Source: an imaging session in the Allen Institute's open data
# Inhibitory neurons in visual cortex keep reporting changes that a running mouse leaves unanswered

A mouse learning to lick for water whenever a striped pattern changed spent half of this hour running instead. Of the 181 changes on which it could have earned water while running, it answered one. Yet the inhibitory neurons of its primary visual cortex marked those changes with a response 1.7 times the usual size, and a moment later the mouse usually braked. The changes were registered, but the lick was missing.

The same 920 neurons held two more surprises. Many of those nearest the brain surface were more active when the patterns stopped than during the task itself. And the switch between sitting and running reached the cells at very different speeds, some at once and others over many seconds.

## The circuit and the experiment

Cortical inhibitory neurons, or interneurons, come in several families. From other work, parvalbumin (PV) cells restrain the cell bodies of excitatory neurons and somatostatin (SST) cells restrain their dendrites. VIP cells mainly inhibit other interneurons. Layer 1, the outermost layer, holds neurogliaform and related cells among the long-range inputs from other brain regions.

In this six-month-old female, all of these families could carry the calcium indicator jGCaMP8s, which brightens when a cell fires. A two-photon microscope followed a 400 µm square of cortex at eight depths, from 39 to 298 µm, about 9.5 times a second. Below, "upper" means the two planes at 39 and 75 µm, nominally layer 1, and "deep" means the four at 187 to 298 µm. Activity is the percentage rise in brightness over a cell's resting level (ΔF/F), and differences are given in percentage points. The recording does not say which family a cell belongs to, so every such assignment is a guess. All measurements come from this one session.

The mouse stood head-fixed on a wheel, at an early stage of training. A grating flashed for a quarter of a second every three quarters of a second, 4,811 times in all. On 267 of these flashes its orientation turned by a right angle, and a prompt lick then earned water. Licking too early postponed the change. The first five changes brought free water, as did any change that followed ten misses in a row.

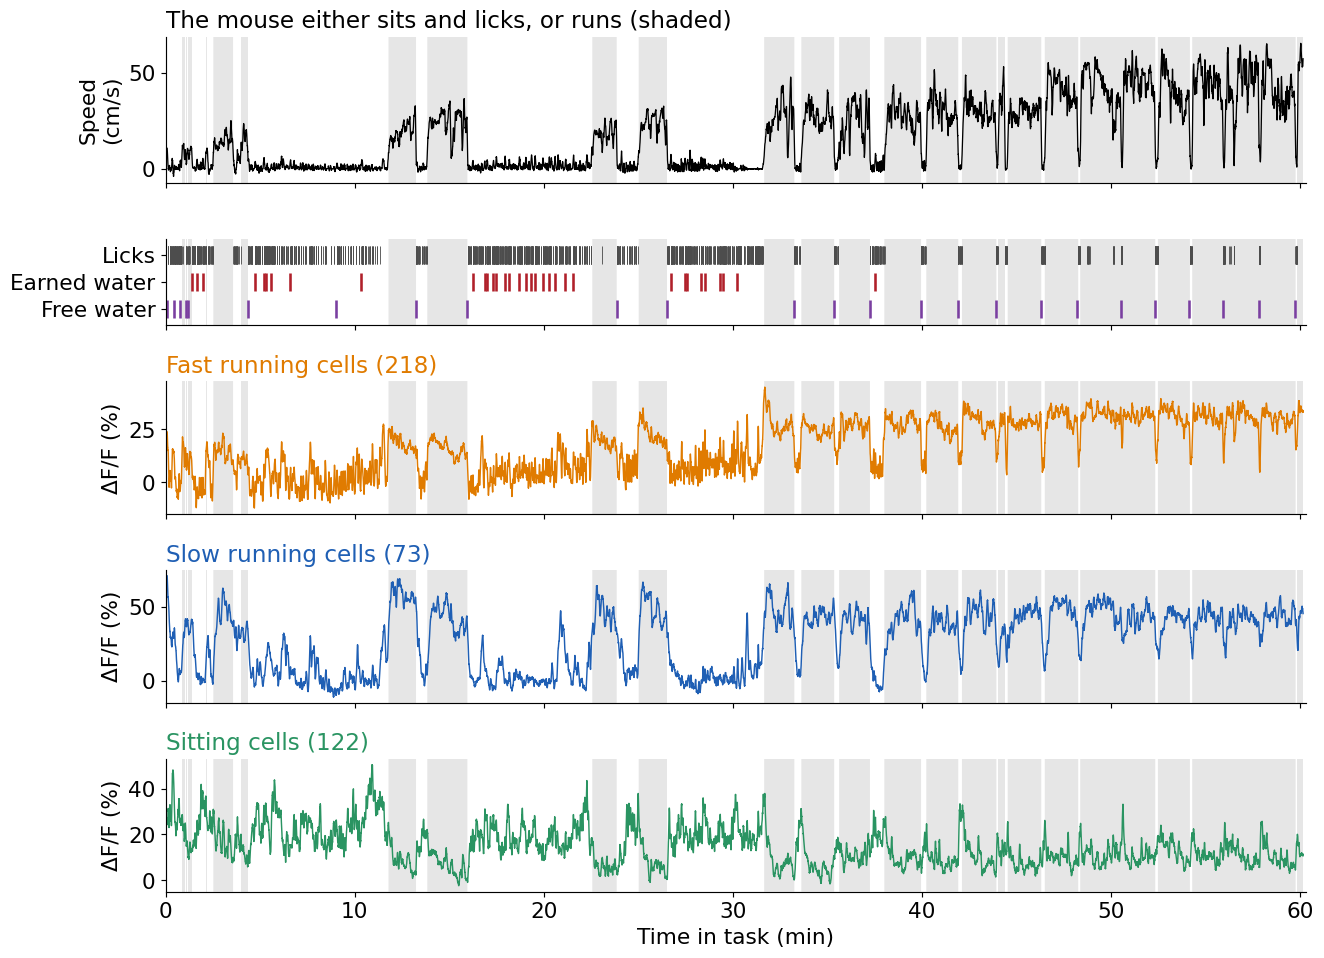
The mouse had two modes, which the figure shows above three groups of interneurons described later. For about 24 minutes it sat and worked. Roughly every five seconds it gave the wheel a short push, here called a lunge, and licked. This was not pure guessing: it licked after 65% of changes, against 31% of repeats that came equally long after its last lick. For about 30 minutes, mostly later and perhaps less thirsty, it ran at a median 31 cm/s and ignored the spout. Free water stopped the running, for as long as seven minutes early on but for only about ten seconds by the end.

## 1. Unanswered changes still drive the interneurons

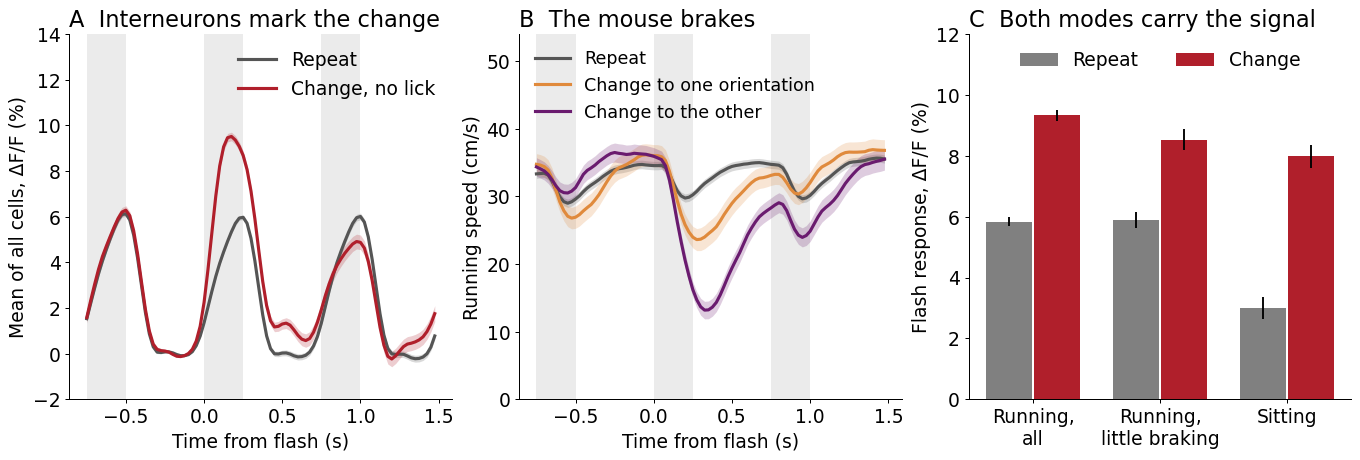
During running, a repeated grating raised the average cell by 5.6 points and a changed grating by 9.4 (panel A; grey bands are flashes). In all, 374 cells (41%) responded significantly more to the change and only about 3% responded less. The enhanced cells made up about a third of the upper planes and 56% of the deepest. The first 0.15 s of population activity was enough to separate changes from repeats on held-out trials, with a score of 0.98 where 0.5 is chance and 1 is perfect.

The legs also responded (panel B). Repeated flashes caused a small dip in speed, starting after about 0.1 s. Between a quarter and half a second after a repeat, the median loss of speed was 6%. After a change it was 47%, although no lick followed within two seconds. The new grating mattered: changes to one orientation cost 22% of the speed and changes to the other 65%. Braking persisted to the end of the hour.

Braking did not create the neural signal (panel C). On the quarter of changes where the mouse barely slowed, the cells still rose by 8.5 points, against 5.7 for comparable repeats. Nor did the signal closely set the braking. With grating, speed and time in the session allowed for, the mean response was not reliably related to it (rank correlation about 0.1), and the detailed population pattern only weakly (0.24).

In the sitting mouse, repeats evoked only 3 points and changes 8 (panel C). Both responses were thus larger during running, but the gap between them shrank from about 5 points to under 4. Within sitting, answered changes evoked somewhat more than missed ones (8.8 against 6.8), but the difference was not reliable in the first 0.15 s and may reflect the lunge itself. Because a clear signal survived during running, the failure to lick probably arose beyond this circuit, where a detected event is turned into an action. The brake could be an inborn orienting reaction or a fragment of the learned response; one session cannot tell.

## 2. One flash uses up the response to change

The extra response did not fade gradually. The second flash of a new grating evoked only 3.9 points, less than a long-repeated one, and the response was back near its usual size about three flashes later. The undershoot appeared even when the mouse barely slowed, but may partly reflect leftover calcium from the change.

Longer exposure to the old grating added nothing. It had usually been shown between 10 and 30 times, and that number did not predict the response to the new one (rank correlation −0.08).

This looks more like fast adaptation than a slowly built expectation. Probably the inputs tuned to one orientation weaken after a single use, a new orientation recruits rested inputs, and interneurons that pool both report the difference. Because changes never came sooner than ten flashes apart, any build-up over the first few repeats would have gone unseen.

## 3. The stream of gratings holds the upper interneurons down

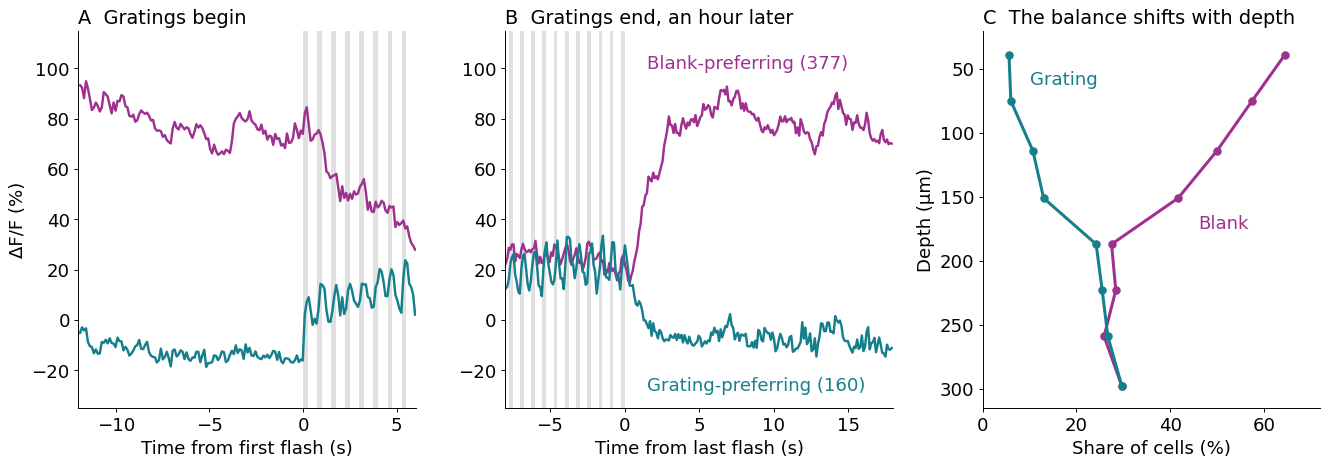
The flashes drove mainly the deep cells. Half of these rose by more than 5 points with the average repeat, against about a tenth of upper cells. The upper cells seemed nearly indifferent to the repeats until the task ended and the screen stayed blank, presumably grey, for 20 s.

Then 377 cells (41%) rose above their average in every 15-second stretch of running during the last quarter of an hour (panel B). An ordinary stretch put a median of six cells over that bar, and at most about 70. The median rise of these blank-preferring cells was 44 points, several times the average response to a change. For 263 cells, the blank exceeded every 15-second stretch of the task once it was under way. Another 160 cells, the grating-preferring group, fell by a median 26 points.

The balance depended steeply on depth (panel C). In the upper planes 61% of cells preferred the blank and 6% the gratings. In the deep planes the shares were about equal, 28% and 27%.

The release was slow. Activity left its usual range about 0.9 s after the last flash ended and was halfway up at 1.5 s, so the half-second gaps in the task were too short to reveal it. Judged only against the moment before each flash, the typical blank-preferring cell looked unmoved or slightly excited, by about 2 points. A nearly flat response to each flash concealed a large standing suppression.

There were only two blank periods, and the opening one carried a fading surge of brightness from the start of imaging, but they agree. Each cell's behaviour in the closing blank matched its behaviour an hour earlier (correlation across cells 0.76; panel A), so surprise at the task's end is not the whole explanation. The mouse did slow from 55 to 25 cm/s when the gratings stopped, running in fits and starts, but that lower speed during gratings produced no rise. Stricter removal of the glow from surrounding tissue left 345 such cells. A contribution from arousal remains possible, because pupil size was not available.

Other work offers candidates. VIP cells can be suppressed by high-contrast gratings (Millman et al., 2020, eLife), and in a version of this task with photographs they are suppressed by familiar images and ramp up when one is omitted (Garrett et al., 2020, eLife). In another study, gratings suppressed the small Sncg family, had mixed effects on VIP cells and on the family that includes neurogliaform cells, and excited PV and SST cells (Bugeon et al., 2022, Nature). A reasonable guess is that the grating-driven deep cells include SST cells whose ascending axons keep the upper interneurons quiet.

## 4. Running recruits some interneurons at once and others over seconds

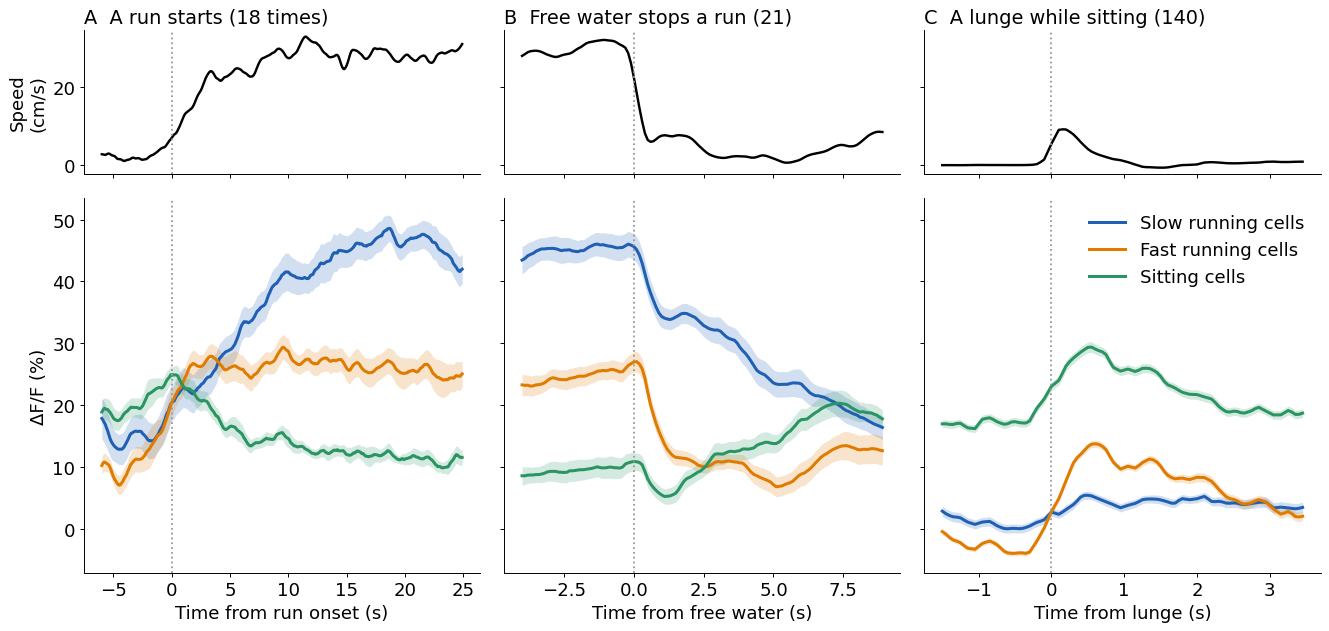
Two thirds of the cells (605) were more active during running than sitting, after allowing for slow drift. Running also roughly doubled the flash response of the driven cells. Both effects are expected from earlier work (Pakan et al., 2016, eLife). The spread in timing is more informative.

Among the 360 cells that tracked movement well, 218 fast cells reflected roughly the last second or less. Another 73 slow cells reflected the last three seconds or more, typically five. The rest lay between, so these are the ends of a continuum. A cell's place on it was moderately stable between the two halves of the session (rank correlation 0.57).

When a run began, the fast cells were already halfway up. Speed itself took about 2 s to get halfway, while the slow cells needed about 5 s and kept climbing for about 15 s (panel A). Free water gave the reverse test, because it halted the mouse abruptly (panel B). Fast cells completed half their fall in about 1 s and slow cells, after a quick first drop, in about 3 s, even when the groups were chosen without using those events.

The two groups therefore report different things. Measured from stillness in the first half of the session, fast cells rose by 13 points for a brief lunge (panel C) and by 20 for sustained running. Slow cells gave a lunge 4 points and sustained running 45. Fast cells mainly signal that the body is moving, and slow cells that it has been running for a while.

They also sat at different depths. Fast cells made up 45% of the population at 187 to 223 µm but only 9% of the upper planes. Slow cells were commonest at 114 to 151 µm, where they were 13% of cells against 6% elsewhere. A sluggish indicator is unlikely to be the whole reason for their slowness, because the same cells dipped by about 7 points within half a second of each flash and recovered by the next.

The fast cells may be PV cells that follow the excitation around them, although Bugeon and colleagues found many PV cells quieter during running. The slow cells may be following a neuromodulator. Acetylcholine-releasing axons in cortex are known to stay active throughout locomotion (Reimer et al., 2016, Nature Communications), and slowly acting receptors could stretch that signal further.

## 5. Some cells are excited by a movement but quieted by a run

A minority of 122 cells (13%) was more active during sitting, by a median 8 points. They made up 23% of the upper planes, only 3% at 187 to 223 µm, and 16% of the two deepest planes. Three quarters of them dimmed during running even before any correction for the surrounding tissue, which typically brightened.

These sitting cells did not simply prefer stillness. A lunge excited 100 of the 122, as it did 83% of all cells. At the start of a run they first rose with the rest, then sank, getting halfway down after about 6 s. When free water stopped a run they first dipped, then climbed for about 7 s.

The simplest reading is that they receive two signals of opposite sign: the fast excitation that most interneurons get with movement, and a slow suppression that mirrors the rise of the slow running cells. Interneuron subtypes differ in whether they carry excitatory or inhibitory acetylcholine receptors, and this tracks their preferred behavioural state (Bugeon et al., 2022). One transmitter could thus push the two groups apart. However, sitting and doing the task coincided in this mouse, so these cells could equally be following engagement.

Water added little to the overall response to movement. In the first second of licking, the population rose by 9.5 points on 33 rewarded attempts and by 8.7 on 140 unrewarded ones, not a reliable difference. Over the next two seconds about 60 cells were higher after reward and somewhat more were lower, but the mouse was also licking far more. The widespread reward burst reported for VIP cells in another task (Szadai et al., 2022, eLife) was not evident, even in the blank-preferring group that may contain many of them.

## 6. Preferences are weak and stable, and concern more than orientation

Individual cells responded similarly to the two orientations, the only ones tested. Among 448 well-driven cells, the median difference between the two responses was only 13% of their sum. Even so, 54% of all cells held reliably different activity levels under the two orientations during running, with speed allowed for.

These small biases lasted. Of 258 cells with a clear preference in the first half of the running time, 99% leaned the same way in the second half. Agreement between running and sitting was lower, at 84%. Still, a readout of orientation learned from the population while the mouse sat and worked was right on over 99% of repeated flashes during the later running. That relied on activity carried over from earlier repeats; the rise to a single flash gave 76%. The code for the task's stimulus survived the mouse's abandoning the task.

Unexpectedly, the cells also separated gratings of the same orientation. Each orientation came in two versions, rotated by half a turn, which presumably moves the light and dark bars. For one orientation 35% of cells told the versions apart, splitting about evenly in their preference. For the other, 64% did, more than distinguished the orientations themselves. Three quarters of those favoured the same version, and the mouse ran faster during it, so a shift in arousal may contribute there. Both sets of preferences recurred across halves of the running time (correlations 0.77 and 0.86).

Pooling many local excitatory cells would explain the weak orientation preferences. The sensitivity to version suggests that this pooling does not average away where the bars fall in the small part of the visual field that this patch of cortex sees.

## 7. The suppressed cells fluctuate together more than the driven cells

During steady running, with the effects of grating and speed set aside, pairs of blank-preferring cells still rose and fell together, partly over seconds, with a mean correlation of 0.16. Pairs of grating-preferring cells reached only 0.03, and mixed pairs 0.02. The contrast held among deep cells alone and among cells of similar signal quality. It was less stark with the surrounding glow left in (0.29 against 0.16). These pairs lay in different planes, so light leaking between neighbours does not explain it.

The coupling barely weakened with distance, from 0.18 within 50 µm sideways to 0.15 beyond 300 µm. This suggests a broadcast input, perhaps arousal or feedback from other areas, that sways the blank-preferring cells more than the grating-preferring ones. During sitting, with its repeated lunges, the separation blurred: the grating-preferring cells joined in (0.13), and the average over all pairs doubled from 0.07 to 0.16.

One result goes against a simple circuit reading. If the grating-preferring cells controlled the blank-preferring cells from moment to moment, the two should fluctuate in opposition, and they did not. Slow running cells and sitting cells were likewise weakly positively correlated within a run (0.05). Shared excitation could mask mutual inhibition, but the opposition between these groups appeared only when the stimulus or the behavioural mode changed.

## What this adds up to

In this mouse, inhibition in the top 300 µm of visual cortex was divided by depth and by time scale. Many deep interneurons followed each flash and each movement. Many upper interneurons were held down for as long as the gratings continued, and shared a fluctuation of their own. Smaller groups tracked, over several seconds, whether the animal had settled into running or sitting. The signal that the grating had changed was present in both modes, and it stayed clear, though somewhat smaller, when the mouse had stopped using it to get water.

